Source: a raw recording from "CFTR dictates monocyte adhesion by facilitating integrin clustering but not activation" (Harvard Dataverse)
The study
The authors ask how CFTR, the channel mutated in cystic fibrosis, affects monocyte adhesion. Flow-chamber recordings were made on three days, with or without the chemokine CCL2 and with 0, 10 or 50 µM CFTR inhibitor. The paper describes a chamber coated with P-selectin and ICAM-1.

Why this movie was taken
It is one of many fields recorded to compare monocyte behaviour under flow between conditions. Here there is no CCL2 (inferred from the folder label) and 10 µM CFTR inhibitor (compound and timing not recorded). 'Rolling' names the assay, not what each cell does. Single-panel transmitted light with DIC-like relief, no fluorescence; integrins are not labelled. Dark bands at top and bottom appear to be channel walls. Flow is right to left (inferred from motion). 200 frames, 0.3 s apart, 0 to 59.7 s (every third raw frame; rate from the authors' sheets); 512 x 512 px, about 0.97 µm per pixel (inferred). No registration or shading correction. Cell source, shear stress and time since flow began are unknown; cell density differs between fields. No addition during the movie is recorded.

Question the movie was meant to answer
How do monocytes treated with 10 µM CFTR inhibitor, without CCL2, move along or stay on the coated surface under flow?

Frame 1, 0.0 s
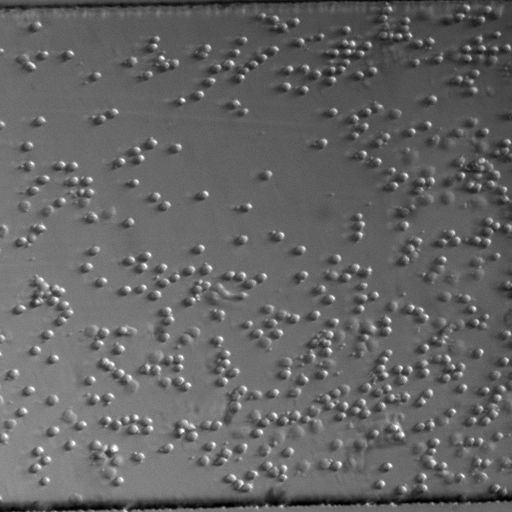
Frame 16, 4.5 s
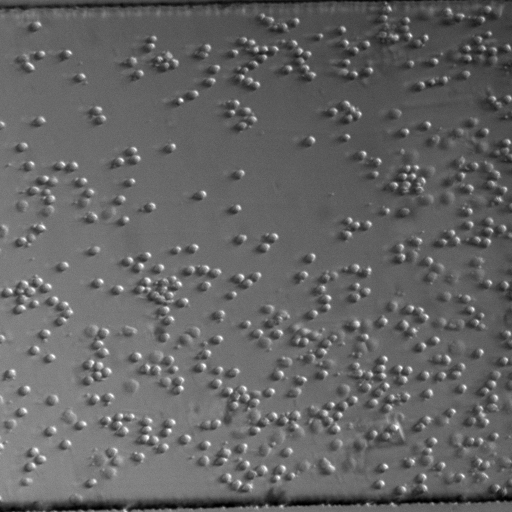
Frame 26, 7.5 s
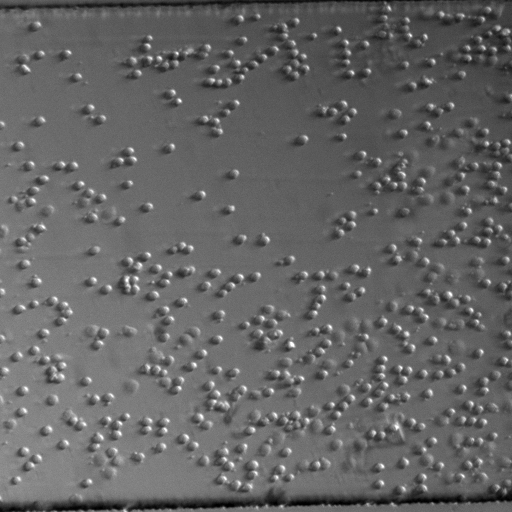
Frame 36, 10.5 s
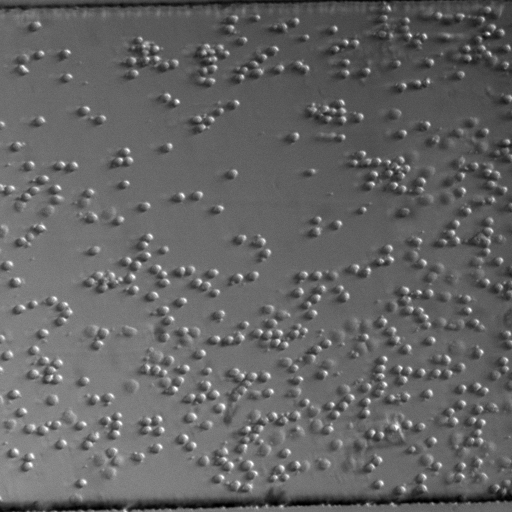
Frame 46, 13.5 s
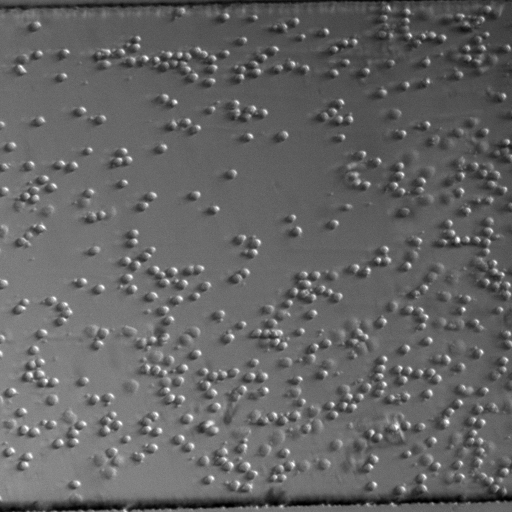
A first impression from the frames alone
A fixed population of pale, apparently wider cells may be spread monocytes that seed captures without chemokine. Seen in frames: several pale discs in the downstream lower half, including one clearly elongated along the flow, keep their place and outline from first to last frame while sharp round cells come and go around them. Notes describe passing groups stopping against such cells, which argues that at least these are on the same wall. Inference: they may be flattened, firmly adherent cells, an arrested state already present without CCL2 and under CFTR inhibition. Counts limited to sharp round cells would miss them. Alternatives are damaged or dead cells, or cells at another height; one pale cell beside a roller does move, so the class is mixed.

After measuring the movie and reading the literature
Some stopped monocytes turn pale and wide
In one movie, 8 to 11 of 107 stationary, not-yet-pale cells became paler and wider within a minute, most likely by flattening onto the coated floor, and rolling cells did not stop beside pale cells more often than elsewhere.

Tests that would prove spreading (contact area, viability, integrin block, a matched dense untreated field) cannot be run on these files. What follows is therefore narrower than the first reader's claim.

White blood cells roll, stop, then flatten. This one field, labelled 10 uM CFTR inhibitor without CCL2, holds pale, wide discs among bright round cells. Of 147 cells stationary for about 54 s, 40 are pale at the start and 39 of them remain so. They keep their place, as reported. They are not a closed set: of 107 not pale at the start, 14 end pale, against 1 of 40 the other way.

By a stricter rule, 11 of 147 dimmed by more than a quarter and widened, and none reversed. The typical stationary cell dims slightly, to 0.935; with this removed, 8 remain against 0. Looser cut-offs give reversals too, 11 to 1, 16 to 2 and 24 to 3, so the change is mostly, not strictly, one-way. Two of the 11 are doubtful because debris touches them, and some sharp controls also dim. Excerpting did not create it: every third raw frame is shown at fixed contrast, medians were 6 s, and the change is visible in single frames beside unchanged neighbours. No projection is involved. Averaging can distort sites that rollers cross.

What are the discs? Rolling cells avoid the 27 palest, at 0.30 of the free-point rate, with planted rollers found there in 133-135 of 135 trials. Most of those 27 therefore probably lie on the rollers' wall; a few are overlapped. I infer flattening at about 65%. Swelling is the main rival: a crude proxy for optical thickness is kept in fading cells, but it scatters widely in others (0.75-1.53) and swelling would keep it as well.

The seeding idea found no support. Of 91 new stops, 8 fell beside a pale cell against 14.5 expected (95% 9-20), and rollers did not gather upstream. Whether stops beside pale cells are under-detected was not tested, so I claim only no enrichment.

Of five other movies, one (CCL2 plus 50 uM) has many pale stationary cells, 16 rising to 20 of 58. Four without CCL2, one at the same dose, have few stationary cells and almost no pale ones. No effect of inhibitor, density or time can be read.

The nearest paper I opened shows HL-60 cells spreading on ICAM-1 after P-selectin-receptor ligation without chemokine (PMC3849276). Only the setting is new. The source paper could not be opened; its record does not mention this.

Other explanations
1. Swelling or dying cells: about 20%. For: pale, wider, no return at the strict cut-off; swelling keeps dry mass. Against full lysis only, and weakly: the thickness proxy does not fall in fading cells as a group (0.88-1.37); changes take tens of seconds. No dye, so not excluded. 
2. Opposite wall or out of focus: about 8% for the class; likely for some blurred discs. For: blur also keeps the proxy; a few discs are overlapped by rollers ((442,421), (455,439)). Against: exclusion ratio 0.30; sharp cells convert in place beside sharp neighbours. 
3. Global dimming or focus drift: explains part. Median fixed cell falls to 0.935, and correction removes 3 of 11 events. It does not explain the 8 left or conversion beside unchanged neighbours. About 3% as the whole cause. 
4. Debris or passing cells altering the 6-s medians: true of perhaps 2 of 11. Not the whole cause: the change is visible in single frames. 
5. A separate larger cell type: under 5% for converting cells; not excluded for the 39 pale throughout. 
6. Pale cells promote capture: under 5% for an effect above about 1.4-fold.

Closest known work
Nearest, opened at passages: PMC3849276. PSGL-1 ligation, no chemokine, raises HL-60 adhesion to ICAM-1 and makes cells spread on it in 10-min time lapse. Same: spreading on ICAM-1 after selectin-receptor engagement. Differs: cell line, antibody ligation, no CFTR inhibitor. Left as new: only the setting (8-11 cells in one inhibitor-labelled field, under flow). 
PMC9692129 (opened at passages): neutrophils on P-selectin with or without ICAM-1 activate beta2 integrin within seconds to minutes under flow; reads activation, not shape. 
PMC4528201 (opened at passages and a section): human monocytes spread on fibronectin, contact area growing about 15 um2/s; static, other ligand. 
PMC13685610 (opened at passages): from work that cites the clustering finding as its own; places spreading after chemokine-induced adhesion; no such spreading in the passages read. 
PMC5291781 (not opened, search abstract only): neutrophils on P-selectin without chemokine show calcium flux under flow.

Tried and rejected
First disc fit returned no output, apparently a timeout; replaced by a template grid. The long-track script stopped on an error in the fifth movie and was redone for all six. First capture script failed on a missing file; rerun in a check. Residual-frame exclusion failed its occluding plant, 0/75 on pale and 0/140 on sharp cells; replaced by the raw-frame test, where free points recovered only 100/225 plants. That would make exclusion look weaker, not create it. Automatic fade times were unusable where rollers crossed. My earlier claims of conserved optical thickness and of strictly one-way change were narrowed after a check. Comparing conditions was rejected: few fixed cells per field and larger typical R in the CCL2 field (median 6).

